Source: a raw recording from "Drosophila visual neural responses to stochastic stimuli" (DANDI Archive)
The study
The authors image neurons of the motion-detection circuit in the optic lobe of living flies during visual stimulation, and alter ion channel expression in single cell types to ask how input timing relates to the speed tuning of motion detection. Tm3 neurons are excitatory medulla inputs to the direction-selective T4 cells.

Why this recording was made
It is one of many, from flies with and without the manipulation, and was not chosen for what it shows. This female fly carries RNAi against the potassium channel slowpoke in Tm3. Tm3 expresses the voltage indicator ArcLight, which dims slightly on depolarisation. One grey panel shows two-photon fluorescence (930 nm excitation). The clip is an excerpt (raw frames 6931-7710 of 10060), four raw frames averaged per movie frame: 195 frames, 0 to 59.69 s, about 0.31 s apart, assuming 13 Hz (the series header says 3 Hz, taken to be an error). Averaging hides fast signals, and voltage changes may be too small to see. The stimulus during the clip is not stored; horizontal stripes or uniform flicker are probably stray stimulus light. Stored frames appear already motion-corrected, so jumps or black margins may remain; bleaching is uncorrected. Smoothed by 1 px, fixed contrast, gamma 0.8, enlarged 2x; scale unknown; possibly rotated or mirrored.

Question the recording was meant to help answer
How does Tm3 membrane voltage respond over time to visual stimuli when slowpoke is targeted, compared with control flies?

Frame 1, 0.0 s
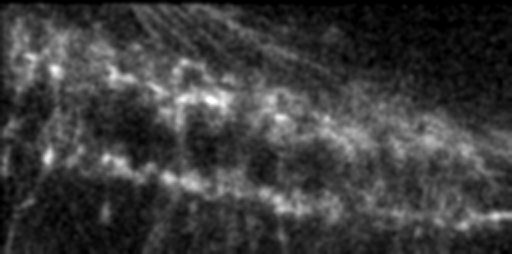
Tm3 neurons carry signals about brightness increases down through the fly's medulla. From other work, each Tm3 collects input in the outer layers, largely from the lamina neuron L1, depolarises to light increments without needing full spikes, and excites T4 dendrites in layer M10 before its axon continues to the lobula. T4 detects direction by comparing inputs with different timing, so how fast Tm3 rises and recovers matters. Slowpoke is a calcium-activated potassium channel that helps repolarise membrane. Its knockdown might prolong or reshape Tm3 responses, which ArcLight would report as slight dimming during depolarisation.

Here the Tm3 population forms two labelled strata. The broader, patchier one is probably the outer arbors, and the narrower, beaded one is probably the terminals around M9-M10 where T4 is contacted. Thin neurites span the sparsely labelled layers between them, matching the columnar axons, and some continue beyond the inner stratum, probably toward the lobula. Fine parallel fibres on the outer side are probably neurites running to cell bodies.

The arbors look continuous and well labelled, but one frame cannot give membrane voltage: bright spots mostly reflect dense membrane or strong ArcLight expression. This is a reference for later changes, with no evident stimulus light.

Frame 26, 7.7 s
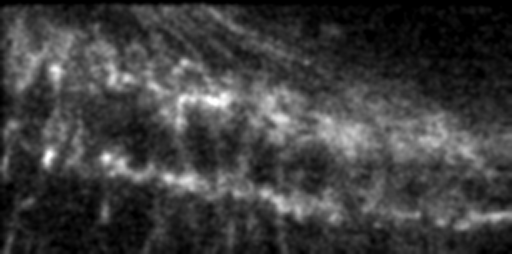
The Tm3 population changes brightness as a whole over these 7.7 s, slightly but in step. The outer arbors and the terminals both dim a little by 3-4 s, then brighten together by about 6-8% up to 7.7 s, while the same varicosities stay brightest and the arbors keep their shape. ArcLight dims on depolarisation, so a mild shared depolarisation followed by repolarisation would look like this. One swing cannot establish that: movement in depth could also dim a whole field, and ArcLight's fluorescent part, a pHluorin, also responds to slow changes in pH. Faster responses, lasting tens to hundreds of milliseconds, would be blurred by the averaging.

On top of this, thin neurites come and go. The fibres on the outer side and the columnar axons between and beyond the strata sharpen, fade and return from frame to frame. Slight brain movement through the focal plane, plus noise, probably explains this, since neurites this thin easily slip out of focus. Flicker in a single neurite is therefore poor evidence of voltage; a change shared by both strata is better evidence.

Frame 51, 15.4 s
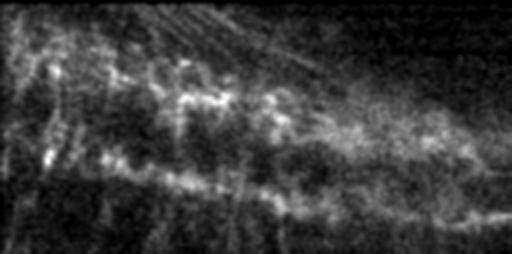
The Tm3 neurons go through a shared dimming and recovery. Both strata are bright around 8-9 s, fall together by about 9-10% to a low near 13.8 s, and are back above their average level by 15.1-15.4 s. The terminals soften after about 12 s as part of this, and the outer arbors dim with them, including the L-shaped branch with its short stalk heading inward. The dimmest moment comes about 10 s after the previous one, near 4 s.

Dimming is the direction expected for depolarisation, and change in both arbors and terminals is what a voltage shift spreading through short Tm3 axons should give. Bleaching does not fit, because the brightness returns within a second or two. A loss of focus is possible but would be expected to alter the arbors' shapes, which hold. If this is voltage, it is slow: the decline takes about 4-5 s, far longer than the times over which slowpoke is expected to act, so a sustained visual drive or a slow change in pH would be likelier than slowed repolarisation alone.

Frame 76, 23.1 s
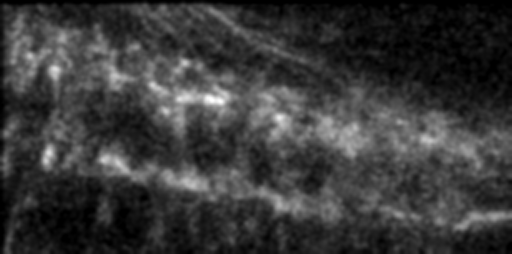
The Tm3 population swings again: both strata brighten to a maximum near 18.5 s, then dim together by about 10% by 21.5-23.1 s. The dimming begins about 10 s after the last one did. The terminals, still crisp around 20 s, soften with the outer arbors rather than on their own. A recurring, shared loss of ArcLight signal fits a population depolarisation driven by something regular, probably the visual stimulus, though its timing is not stored.

One column shows what focus does by contrast. Around 16.6 s a thin neurite can be followed from a bright outer varicosity, through fine branches between the strata, almost to a bright terminal, so these are probably parts of one Tm3 cell. By 23.1 s the neurite and branches are faint, while the swellings at both ends are only somewhat dimmer. Depolarisation would probably spread along the cell and dim all of it by a similar fraction, not nearly erase its thinnest part; slight movement out of focus explains that extra loss better. Any effect of slowpoke knockdown on response timing remains untested here.

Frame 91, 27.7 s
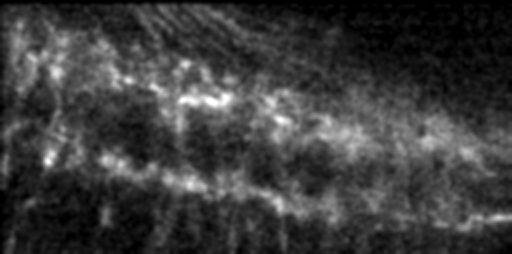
The Tm3 neurons reach another shared low at about 24.0 s and then recover. Both strata, the L-shaped branch and the outer varicosity beside the followed column all dim together there, to roughly 5-12% below their average, and the two strata regain about 10% by 27.7 s. The return starts between 24.3 and 24.9 s and continues more slowly. This is the third low, and the lows fall near 4, 14 and 24 s: a rhythm this regular is unlikely to come from random brain movement and fits repeated depolarisation and repolarisation under a periodic visual stimulus, although a stimulus-locked movement or slow pH change could contribute.

Some of the wiring becomes clearer as the signal returns. Several axons beyond the inner stratum, faint at 23.1 s, are distinct from about 26 s, probably on their way to the lobula. In the followed column, the thin process by 27.7 s again links the outer varicosity to the branches near its terminal, a change larger than the overall brightening and so probably partly focal. The L-shaped branch's stalk can be followed faintly toward the terminals at 26.2 s, so it probably leads into a columnar Tm3 axon.

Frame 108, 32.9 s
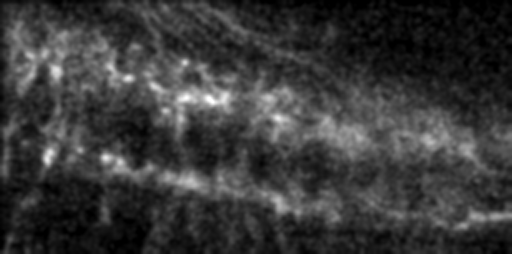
The Tm3 neurons start this interval in the bright part of the cycle and then dim together again, by about 8-9% from 28-29 s to 32.9 s. The inner stratum is lower and smoother at 32.9 s, and the outer arbors fall with it. The decline begins about 10 s after the previous one, so the dimmer terminals are better explained by the shared cycle, probably depolarisation, than by a focal shift of one stratum. The outer varicosity next to the followed column dips at 29.8 s and is distinct again by 30.5 s, which is brief and local, so focus or noise explains it better.

Focus still adds anatomy. In the followed column, a thin process leaves the inner side of the bright terminal at 30.2 and 32.0 s and reaches the bent axon segment beyond, so this Tm3 cell probably gives off its M9-M10 terminal and continues toward the lobula. That fits the known Tm3 form, in which one axon supplies both T4's input layer and the lobula. Any slowpoke effect on response timing remains unresolved.

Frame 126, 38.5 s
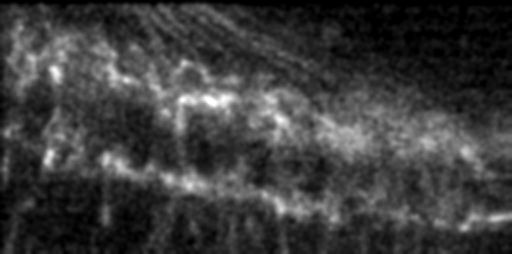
The Tm3 population passes through its deepest shared low yet, at about 34.2 s, and recovers. Both strata fall to roughly 10% below average there, then gain about 11% by 38 s, quickly at first and more slowly afterwards. The terminals look crisp by 34.8-35.7 s because this recovery has begun, and the L-shaped outer branch dims and returns with them. The low comes 10 s after the one at 24 s. Arbors and terminals moving by a similar fraction at the same moment is what a shared repolarisation would produce, whereas small focal movement should change the strata differently. The followed column's terminal dims alone at 37.5 s while others stay bright, so that is ordinary flicker.

The stalk of the L-shaped branch can now be followed more clearly: at 38.5 s it continues as a thin process across the sparsely labelled layers to the inner stratum. This strengthens the earlier guess that it is a columnar Tm3 axon, linking the outer arbor that collects input to a terminal where T4 is probably contacted. Faster responses, where slowpoke loss should matter, remain unresolved.

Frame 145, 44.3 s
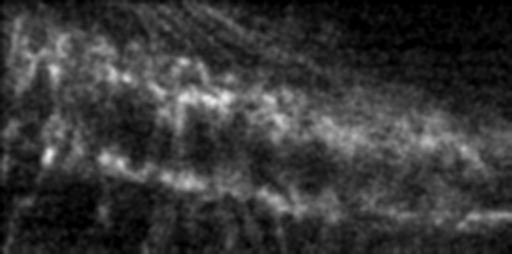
The Tm3 neurons repeat the cycle: both strata are bright around 39 s, step down a little after 39.4 s, and sink together to about 8% below average at 44.3 s. The low again comes about 10 s after the previous one. The L-shaped outer branch, the varicosity and several terminals all dim, and so do the fibres on the outer side, as expected if the ArcLight signal drops throughout the cells. Depolarisation is the likeliest voltage reading; a focal shift alone would have to recur every 10 s.

Local changes still behave differently. In the followed column, the outer varicosity dims markedly at 39.4 s and is bright again by 40.3 s, while the terminal at the other end stays bright. If both belong to one Tm3 cell, a depolarisation lasting that long should probably spread along the short axon and dim both, so the varicosity more likely slipped briefly out of focus. At 41.2 s a thin process again runs from the terminal's inner side to the bent axon segment beyond, supporting a single axon that continues toward the lobula.

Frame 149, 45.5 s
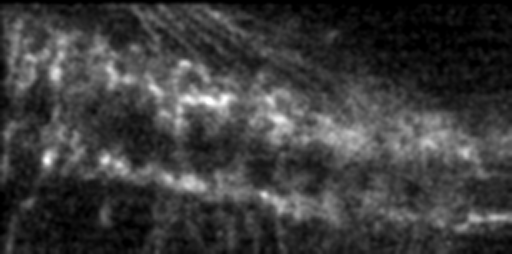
The Tm3 neurons leave their dim phase abruptly. Between 44.3 and 44.6 s the outer arbors brighten by about 8% and the terminals by about 6%, and both continue slightly upward to 45.5 s. The L-shaped outer branch rises by the same fraction. Recovery at this point in the cycle also followed the earlier lows, so it is not just a bad frame ending. A voltage change should scale ArcLight's brightness throughout the cell, as seen here, and a repolarisation within about 0.3 s would be well within Tm3's speed. If the rhythm follows a stimulus, this is probably the moment when the stimulus switched, though that is not recorded.

Some movement is superimposed: the fibres on the outer side separate into distinct parallel strands by 45.2-45.5 s, while a dark margin widens at the frame edge from 45.2 s, after the brightening, indicating that the motion correction shifted the image. One terminal farther along the inner stratum is compact at 44.6 s, diffuse at 45.2 s and compact again at 45.5 s, which is ordinary flicker. None of this shows how slowpoke knockdown alters timing.

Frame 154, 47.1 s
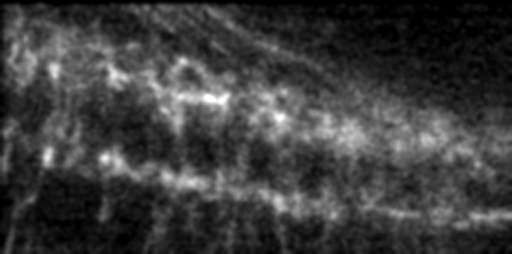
The Tm3 neurons stay in the bright part of their cycle, and both strata brighten by another 2-3% to 47.1 s. This slow rise after the quicker recovery fits membrane that continues to repolarise, or a slower pH recovery in the indicator, and it is shared by arbors and terminals.

The L-shaped outer branch shows smaller changes that are not shared. A gap appears partway along it at 46.2 s and closes by 46.5 s, while its far end hardly changes. Membrane so close together should be at nearly the same voltage at this time scale, so focal movement or noise explains the gap better than local depolarisation. The arch-shaped arbor beside it, broken at 46.2-46.5 s, is nearly complete at 47.1 s, and many fibres on the outer side blur, which fits a slight tilt. In the followed column, a process again joins the bright terminal to the bent axon segment at 46.8 s, supporting a single axon continuing inward. Slowpoke's effect on timing remains untested.

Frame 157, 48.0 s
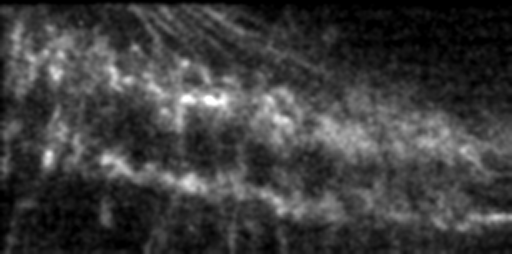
The Tm3 neurons hold their bright level, with both strata 2-4% above average throughout, so the population is probably still in its more repolarised phase and shows no new response in this 0.6 s.

Within the L-shaped outer branch, the corner and the adjoining stalk are slightly brighter by 48.0 s, and a faint gap reopens along the branch, while the far end stays bright throughout. Changes confined to parts of one short branch look like membrane moving through focus, or noise, rather than one part of the branch changing voltage. The fibres on the outer side sharpen into separate strands as the corner brightens, while the bent axon segment beyond the inner stratum fades by 48.0 s. Opposite changes at the two depths fit a slight tilt.

At 47.7 s the stalk can be traced faintly inward to a terminal that is becoming more compact, supporting its reading as a columnar Tm3 axon. Any slowing of repolarisation by slowpoke knockdown remains untested.

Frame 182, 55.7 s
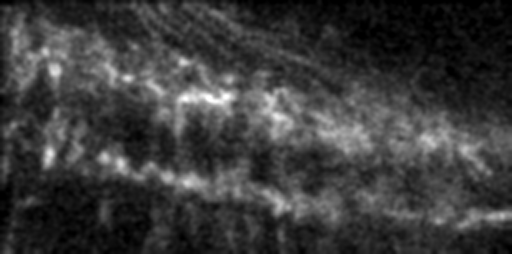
The Tm3 neurons go through one more full dimming: both strata fall from their bright level at about 49.5-50.5 s, reach a low near 54.2 s about 8-9% below the earlier peak, and are largely recovered by 55.7 s. This matches the earlier lows at 10 s spacing. The brightness returns to nearly the same level each time, so there is little sign of marked bleaching.

The corner of the L-shaped outer branch dims more than the rest from about 50.5 to 54.5 s, most clearly at 51.7 s when a spot farther along stays bright, and by 55.7 s the branch is almost continuous. The shared part of this probably reflects voltage, the extra loss at the corner shifting focus.

The column followed earlier gives a clear view of the inward axon: at 51.7 and again at 54.5 s, a thin process runs from the bright terminal to the bent segment beyond, then fades by 55.7 s while the terminal remains. The process is clearest while the population is dim, so its visibility reports focus rather than voltage. Seeing the same path repeatedly strengthens the reading of one Tm3 axon passing its M9-M10 terminal toward the lobula. Slowpoke's effect on timing remains untested.

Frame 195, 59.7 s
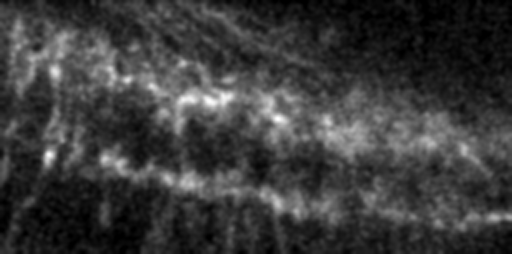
The Tm3 neurons return to the bright phase of their cycle by 57.8 s, a few per cent above their level at 55.7 s, and begin to slip back by 59.7 s, at about the point where earlier declines started. Six such cycles of about 10 s fit in the minute, so the population's ArcLight signal is rhythmic rather than steady. Regular repolarisation and depolarisation under a repeating stimulus is the likeliest reading.

The stalk of the L-shaped outer branch follows its own course: it weakens at 56.9 s, is strong at 57.8 s, is faint again near the corner at 58.5 and 59.1 s and mostly returns by 59.7 s, while the rest of the branch stays bright. Depolarisation should affect such closely connected membrane together, so focal movement or noise explains this better.

The followed column is now nearly continuous: at 59.7 s a process runs from the outer varicosity through the terminal to the bent segment and onward, probably toward the lobula. This is strong support for one Tm3 cell linking its outer arbor, M9-M10 terminal and onward axon. Whether slowpoke loss changes response timing still needs unaveraged, stimulus-aligned traces compared with control flies.

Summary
Tm3 neurons collect brightness-increase signals in the outer medulla, largely from L1, and pass them as graded depolarisations to T4 dendrites in M10. T4 compares inputs with different timing, so Tm3's rise and recovery matter; slowpoke normally helps repolarise membrane.

Here the labelled Tm3 population forms an outer arbor stratum and an inner beaded stratum, probably terminals at M9-M10, joined by thin axons. Through all 59.7 s both strata brighten and dim together in six regular cycles of about 10 s, by roughly 8% from dimmest to brightest. The lows fall near 4, 14, 24, 34, 44 and 54 s. The signal sinks for about 5 s, recovers about half of its loss within about half a second, and rises slowly for 4 s more. Arbors, terminals and cell-body fibres change by similar fractions at nearly the same moment, without a change in their shapes, and there is little bleaching. Dimming is the direction of depolarisation, so the population is probably being depolarised and repolarised by a repeating stimulus. Faster, local changes (the outer varicosity at 39.4 s, parts of the L-shaped branch at 46.2 and 56.9-59.1 s) are better explained by focus and noise.

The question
This movie answers only part of the question. In this slowpoke-knockdown fly, Tm3 shows a shared, slow, periodic ArcLight change that looks like a response. Clips from other flies, placed at different points in their recordings, support an external cause: the same 10 s cycle, dimmest at nearly the same point counted from the recording's start, appears in two other knockdown flies and in two of three controls (one weakly), though not in the third, dim control. The rhythm therefore does not require slowpoke loss. It is largest here (3.7% either side of the mean, against 1.2-1.7% in the other knockdown flies and 0.1-1.7% in controls), but depth, expression and movement differ between flies, so this is not evidence of a knockdown effect. Stimulus-locked brain movement, a slow pH change sensed by ArcLight's pHluorin (PMC3842285) or an instrument cycle cannot be fully excluded, and the times depend on the 13 Hz rate. Responses lasting tens to hundreds of milliseconds, where slowpoke loss should act, are blurred by averaging. Stimulus times, unaveraged traces and more controls are needed.

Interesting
1. The cycle is not equally strong everywhere: about 2.3% either side of the mean in the columns at one end, including the followed column, and about 4-4.6% in the middle, in both strata. Different stimulus positions on the retina could cause this, or uneven background and movement. The gradient is clear, its cause unknown; receptive-field mapping would test it.

2. One probable Tm3 cell can be followed from outer varicosity through its terminal to an axon continuing inward (51.7 and 54.5 s in part, 59.7 s most fully). Varicosity and terminal both follow the cycle, so voltage at the two ends could be compared within one cell. Moderately confident; single-cell labelling would test continuity.

3. The L-shaped branch runs along the outer stratum while its stalk heads inward (38.5, 47.7 s). It might gather input from neighbouring columns, as known multicolumnar Tm3 arbors do (PMC5435463). The shape is clear, single-cell origin uncertain; sparse labelling would test it.

4. Terminals are beaded and unequal but form a thinner, more continuous line toward one end throughout. This could reflect ArcLight expression, the imaging plane's angle or regional arbor differences; a co-expressed membrane marker would help separate these.

